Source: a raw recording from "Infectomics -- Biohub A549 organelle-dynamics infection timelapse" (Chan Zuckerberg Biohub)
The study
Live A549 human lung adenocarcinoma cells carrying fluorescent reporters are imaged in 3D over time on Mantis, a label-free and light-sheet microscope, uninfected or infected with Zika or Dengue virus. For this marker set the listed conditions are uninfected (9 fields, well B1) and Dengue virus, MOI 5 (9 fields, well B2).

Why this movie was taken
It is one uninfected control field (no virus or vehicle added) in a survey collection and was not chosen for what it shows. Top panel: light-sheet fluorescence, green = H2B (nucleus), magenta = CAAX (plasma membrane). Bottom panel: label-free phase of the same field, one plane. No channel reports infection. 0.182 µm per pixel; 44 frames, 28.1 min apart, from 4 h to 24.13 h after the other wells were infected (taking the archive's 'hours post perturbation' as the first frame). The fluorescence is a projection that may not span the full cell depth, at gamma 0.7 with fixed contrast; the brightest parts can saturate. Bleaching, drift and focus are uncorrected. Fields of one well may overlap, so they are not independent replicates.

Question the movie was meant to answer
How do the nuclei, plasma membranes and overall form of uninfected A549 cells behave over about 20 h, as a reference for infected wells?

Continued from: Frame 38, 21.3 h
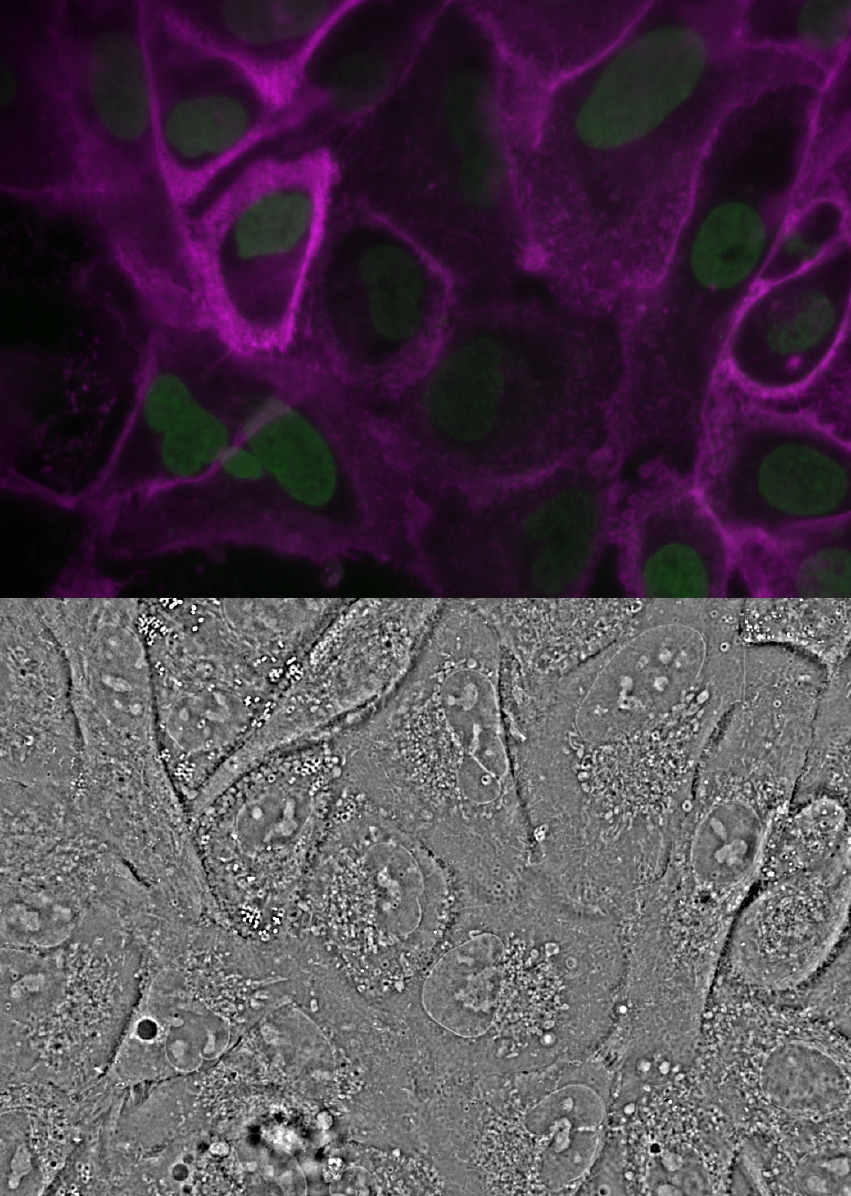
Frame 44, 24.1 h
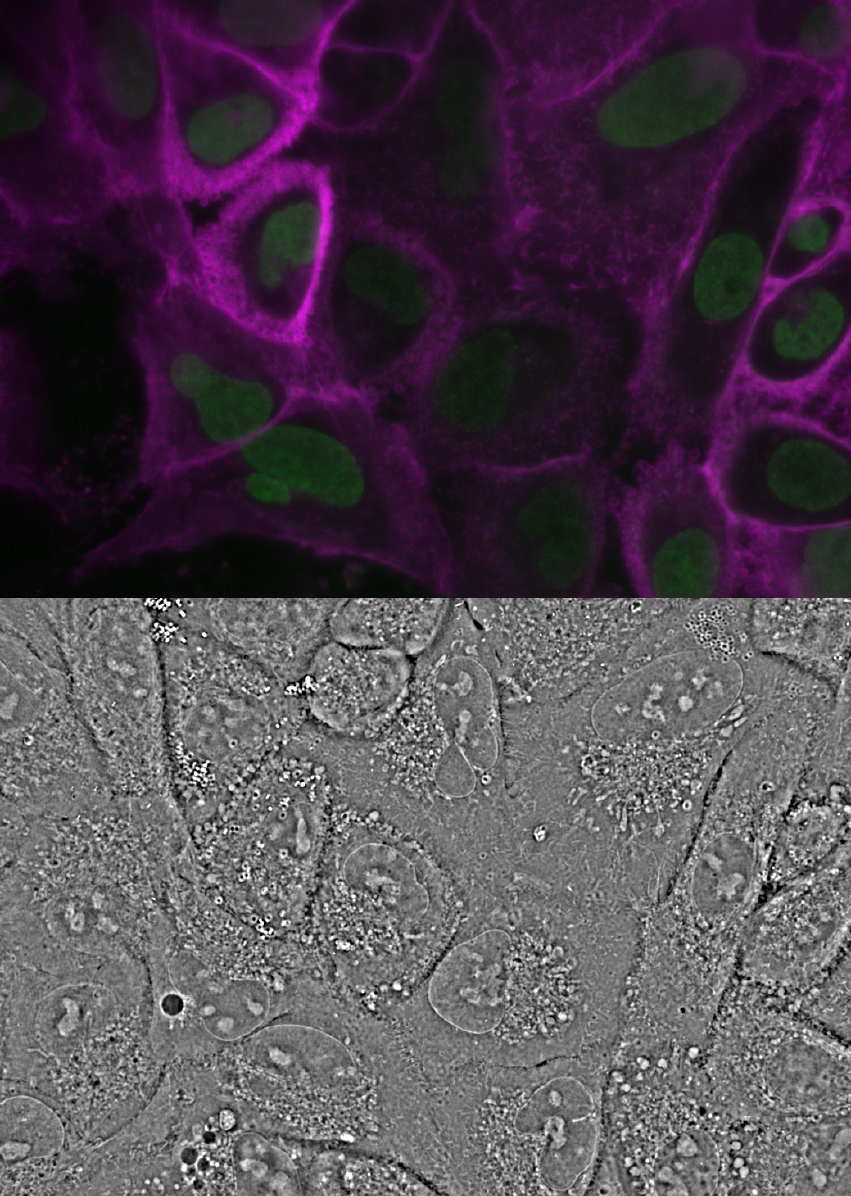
The elongated cell that had wedged an arm between the upper sisters has itself divided. It withdrew the arm and rounded by 21.8 h, and two round bodies had separated by 22.7 h. Withdrawal was therefore at least partly mitotic rounding, as adhesions loosened and cortical tension rose. The daughters, each CAAX-rimmed, now flatten against each other; their H2B is too faint to judge chromatin shares, and abscission is unresolved.

With the wedge gone, the parted sisters have closed most of the gap while keeping distinct borders, consistent with their abscission. The lower sister's nucleus became notched from about 22.7 h, again showing lobing that develops in interphase.

The slow pair at the sheet's right is finally flattening. Both daughters now have clear nuclei, one C-shaped, supporting successful chromatin segregation.

Beyond the lobed-nucleus cell, phase shows nucleated, CAAX-dim cells across much of the membrane-dark margin, so cell cover is more complete than CAAX alone suggests. The corpse's refractile debris there has largely gone, perhaps carried away or out of focus.

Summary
These uninfected A549 cells formed a flat, motile epithelial sheet that maintained its coverage through protrusion, neighbour exchange and division. Early on, a probable post-mitotic pair respread as its nuclei enlarged (4.0–5.4 h), while a cell with bright CAAX membrane moved forward, probed over its neighbours and withdrew its front (4.9–6.3 h). The cell with the bright bilobed nucleus was in prometaphase at 6.8 h and had furrowed by 7.7 h, with very unequal visible chromatin. Its furrow regressed between 8.7 and 9.1 h, and the cell rounded, blebbed and fragmented between 12.0 and 12.9 h, probably by apoptosis. A neighbour then spread and migrated into the vacated area (13.4–15.7 h). Four more cells divided, two by 17.1 h, one by 19.0 h and one by 22.7 h. Two others at the field's edge rounded and respread (15.2–17.6 h), probably also dividing. The four furrows held while in view, but only one sister pair was parted in a way that makes abscission likely. Rounding on retraction fibres and later respreading probably reflect rising, then falling, cortical tension as adhesions loosen and re-form.

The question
The movie answers this partly. Interphase nuclei were mostly smooth, but lobes, indentations and small attached bodies were common from 4.0 h without virus; lobed nuclei also appear in two other fields of this well, which may not be independent. Plasma membranes ruffled, retracted and rejoined within about half an hour (4.0–6.3 h), and blebbing accompanied both mitosis (7.3–7.7 and 17.1 h) and death (12.4–13.4 h). Most cells stayed flat and adherent to 24.1 h. Lobing, rounding, blebbing or an occasional death alone therefore cannot identify Dengue infection. One field cannot give rates of division or death, and no infected field was compared. Progressive H2B and CAAX dimming, probably including bleaching, prevents reading intensity as expression, the projection hides some chromatin and membrane overlap, and some cells carry so little CAAX that only phase reveals them.

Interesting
A bilobed-nucleus cell showed lopsided chromatin, furrow regression and death within about 5 h. Its summed H2B fell no more than that of undivided neighbours, so it probably kept most of its replicated genome. The order is clear; causation is uncertain, since light damage could contribute. Tracking many divisions at different light doses, with full-depth chromatin, midzone and caspase reporters, would test this.

Nuclear lobing may have two origins. One small lobe persisted from 4.0 to 24.1 h through migration and rotation, whereas other nuclei gained or lost indentations within hours. I am fairly confident of the difference, less so of its causes: lasting envelope or chromatin architecture versus cytoskeletal force. Lamin imaging, 3D reconstruction and actomyosin or microtubule inhibition could separate them.

Intense CAAX bodies appeared by 7.3 h in one cell that still divided by 19.0 h. About two to five were visible at most times, the number rising and falling without a lasting trend, so fusion cannot be told from movement in depth. Similar bodies occur in another control field. They may be endosomes or lysosomes, compatible with proliferation; their identity is a guess. Rab5, Rab7 and LAMP1 markers with faster, full-depth imaging would test it, and reporter overexpression should be controlled.

